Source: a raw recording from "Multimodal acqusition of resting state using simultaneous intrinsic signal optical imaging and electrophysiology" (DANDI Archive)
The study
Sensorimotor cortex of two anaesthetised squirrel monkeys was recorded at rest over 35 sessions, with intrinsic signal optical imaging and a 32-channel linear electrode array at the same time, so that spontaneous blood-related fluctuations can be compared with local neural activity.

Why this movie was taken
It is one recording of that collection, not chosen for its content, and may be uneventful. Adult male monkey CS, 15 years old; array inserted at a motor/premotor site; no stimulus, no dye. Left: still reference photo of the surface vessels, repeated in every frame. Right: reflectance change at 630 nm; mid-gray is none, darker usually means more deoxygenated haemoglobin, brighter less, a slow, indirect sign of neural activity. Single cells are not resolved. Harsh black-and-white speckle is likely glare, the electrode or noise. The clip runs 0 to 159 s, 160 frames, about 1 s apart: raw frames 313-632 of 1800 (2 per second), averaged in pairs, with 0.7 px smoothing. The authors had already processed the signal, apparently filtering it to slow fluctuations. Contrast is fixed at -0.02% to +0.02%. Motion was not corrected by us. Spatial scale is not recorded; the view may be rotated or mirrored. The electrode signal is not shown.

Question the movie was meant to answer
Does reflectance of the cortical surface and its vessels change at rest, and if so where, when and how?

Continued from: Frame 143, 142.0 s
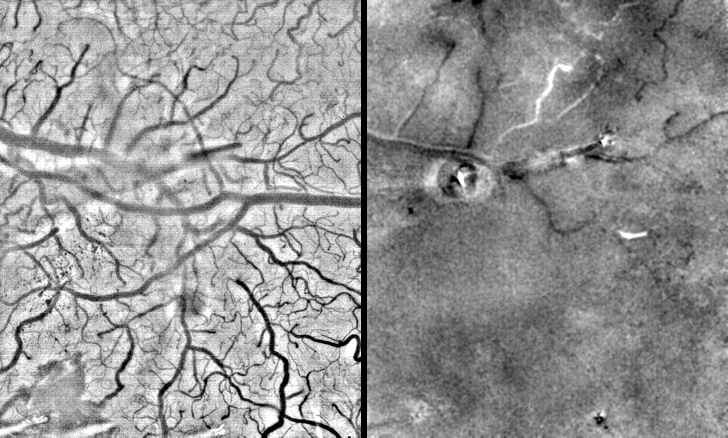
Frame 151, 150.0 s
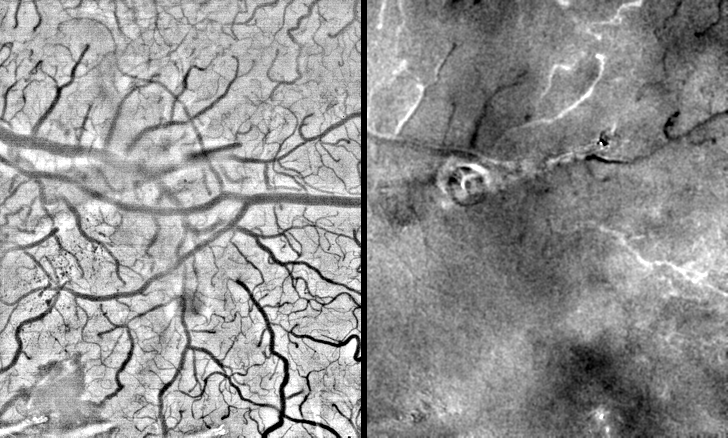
Better-oxygenated blood is refilling the winding vein, after the tissue that feeds it recovers. Tissue at the vein's far end brightens from 141–143 s and strongly by 145–146 s. The far stretch follows almost at once, while the near stretch is still dark; brightness reaches it at 147–150 s, as its deoxygenated blood clears, repeating the far-to-near drainage. Farther from the trunks, another territory darkens sharply from 149 s, probably because oxygen use exceeds inflow there, while an earlier dark patch fades.

Across the trunks, tissue around the side vein brightens by 145–147 s, then that vein brightens down to its base by 149–150 s, again fitting drainage. The forked vein switches sources as its inner arm fades and its outer arm strengthens. The hooked vessel and adjoining vein darken beside deoxygenated corner tissue.

The pale vessel's darkness spreads from its stem into both branches, then persists mainly in one. Base-first order is not simple tip drainage, so inputs near the base or in the earlier branch probably dominate its stem. The short tributary dims from 147 s, with the tissue beside it past its peak.

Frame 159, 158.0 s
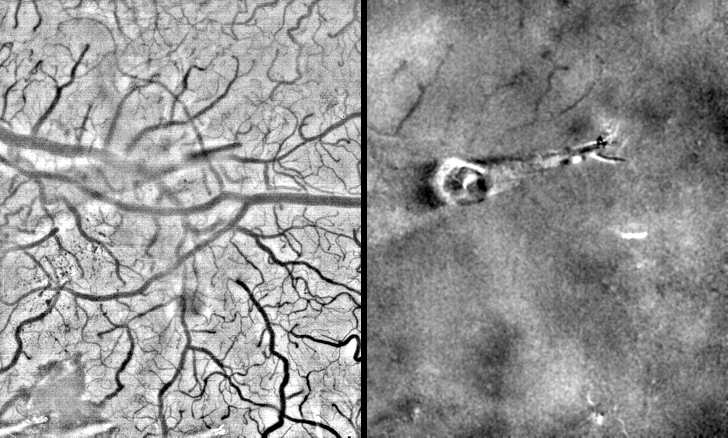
Several veins are losing the better-oxygenated blood they carried at 150 s, while tissue oxygen balance keeps shifting locally. The winding vein fades first near the trunk and is almost indistinct by 157 s. The sharply dark territory farther out shrinks through 155 s and gives way to brighter tissue, probably as inflow recovers, while a neighbouring patch darkens over 157–158 s.

Across the trunks, the side vein and forked vein dim by 154–155 s and are dark by 157–158 s. Tissue around the side vein stays bright then, so its blood probably reflects an earlier or more distant tissue state. The hooked vessel and adjoining vein instead clear by 154 s. The pale vessel's darkness strengthens to 154–155 s, then leaves the stem while lingering in its branches, so cleaner blood again seems to enter near its base.

The winding vein's short tributary brightens again from 154 s, as nearby tissue turns brighter, although the vein it joins is fading. The side and forked veins reverse almost together, so a shared change in trunk flow or pressure cannot be excluded.

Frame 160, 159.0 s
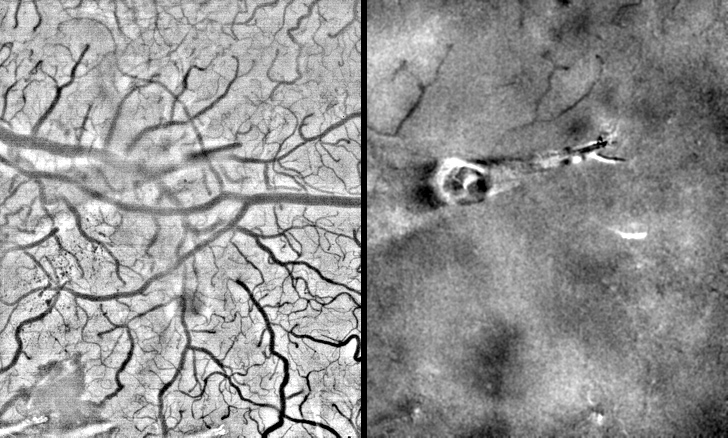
Deoxygenated blood continues to fill the forked and side veins, while tissue across the central trunks keeps desaturating in small, separate territories. In one second both arms of the forked vein become more continuous and darker, as does its lower course, and the side vein darkens to its base. The tissue around the side vein stays bright, so this blood probably left tissue earlier or farther away. Near the forked vein's tips, a dark patch strengthens and could be adding to its load.

Across the trunks, the patch that began darkening at 157 s deepens, as does a weaker one nearer the winding vein, probably because oxygen use exceeds inflow. The winding vein remains indistinct, so no new pulse has visibly entered it. Its short tributary stays bright.

The clip therefore ends mid-fluctuation: at rest, reflectance changes regionally over seconds, often in tissue before veins, but its neural share cannot be judged without the electrode trace.

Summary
Arteries supply capillary beds around neurons and astrocytes, and veins return the blood to a collecting trunk, one of two large central vessels. The other trunk and a pale vessel crossing the forked vein hardly changed, so they are probably arteries. Tissue darkens when oxygen use exceeds inflow, or possibly when blood volume rises, and brightens when inflow recovers. Neighbouring territories did this repeatedly, out of phase.

Tissue beside the winding vein peaked bright near 22 s and the vein followed at 27–28 s. Clear far-to-near sequences came later: bright from 117–118 s to 120–123 s, dark from 126 s to 137–140 s, and bright from 141–143 s to 147–150 s. At 62–69 s the vein darkened from mid-course in both directions, and at 75–81 and 95–105 s its trunkward part changed first. A short tributary followed the tissue around it throughout. A distant territory desaturated from 33 s, peaked near 37 s and had largely recovered by 43 s.

Across the trunks, the forked vein was dark at 0 s, bright at 36 s, dark from tips to stem at 43–50 s, bright by 92 s, dark by 114 s, bright by 140 s and dark at the end. The pale vessel is a vein: its blood runs along the trunk wall on one side of its mouth.

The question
Yes, reflectance changes at rest, in both tissue and vessels. The movie answers whether, where and when clearly, but how only partly. Changes are regional and last seconds to tens of seconds: veins reverse between 0 and 36 s, one territory darkens strongly at 36 s, the winding vein is dark at 69 s, and different vessels carry opposite states at 129 s. Ordered changes at 22–28, 116–123, 126–140 and 141–150 s support drainage, although some vein changes had no matching source or ran the other way. Signal on the array is unreliable, but movement of the whole picture explains little of the vein changes. Almost no variation is faster than about 0.1 Hz, as in two other recordings, so filtering limits any claim about rhythm. The neural contribution cannot be judged without the electrode trace; in mice, slow oxygen fluctuations persisted when local activity was silenced (PMC8282088).

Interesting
First, the pale vein often changed stem-first, at 71–75, 97–105, 115–131 and 140–145 s, against simple tip-to-stem drainage. At 115–131 and 140–145 s its stem changed with or before one branch, and the other lagged. Blood from the faster branch and inputs near the stem could explain this; confidence is moderate. It also changed tip-first at 0–10 s. Tracking blood from each branch would test it.

Second, oxygenation fronts took about 4 to 13 s to travel the winding vein, yet other reversals were nearly simultaneous or began near the trunk. Surface venous blood usually moves faster, so the fronts may reflect tributaries draining successive territories rather than one travelling bolus. The three late sequences are well supported; this explanation is a guess. Laser speckle or tracer transit imaging with a known scale would separate them.

Third, the distant territory at 33–43 s darkened as a unit with a sharp side near a surface branch. It could be one artery's supply field constricting, or a local neural event. Confidence is low. Repeated events, flow imaging and electrodes inside and outside it would help.

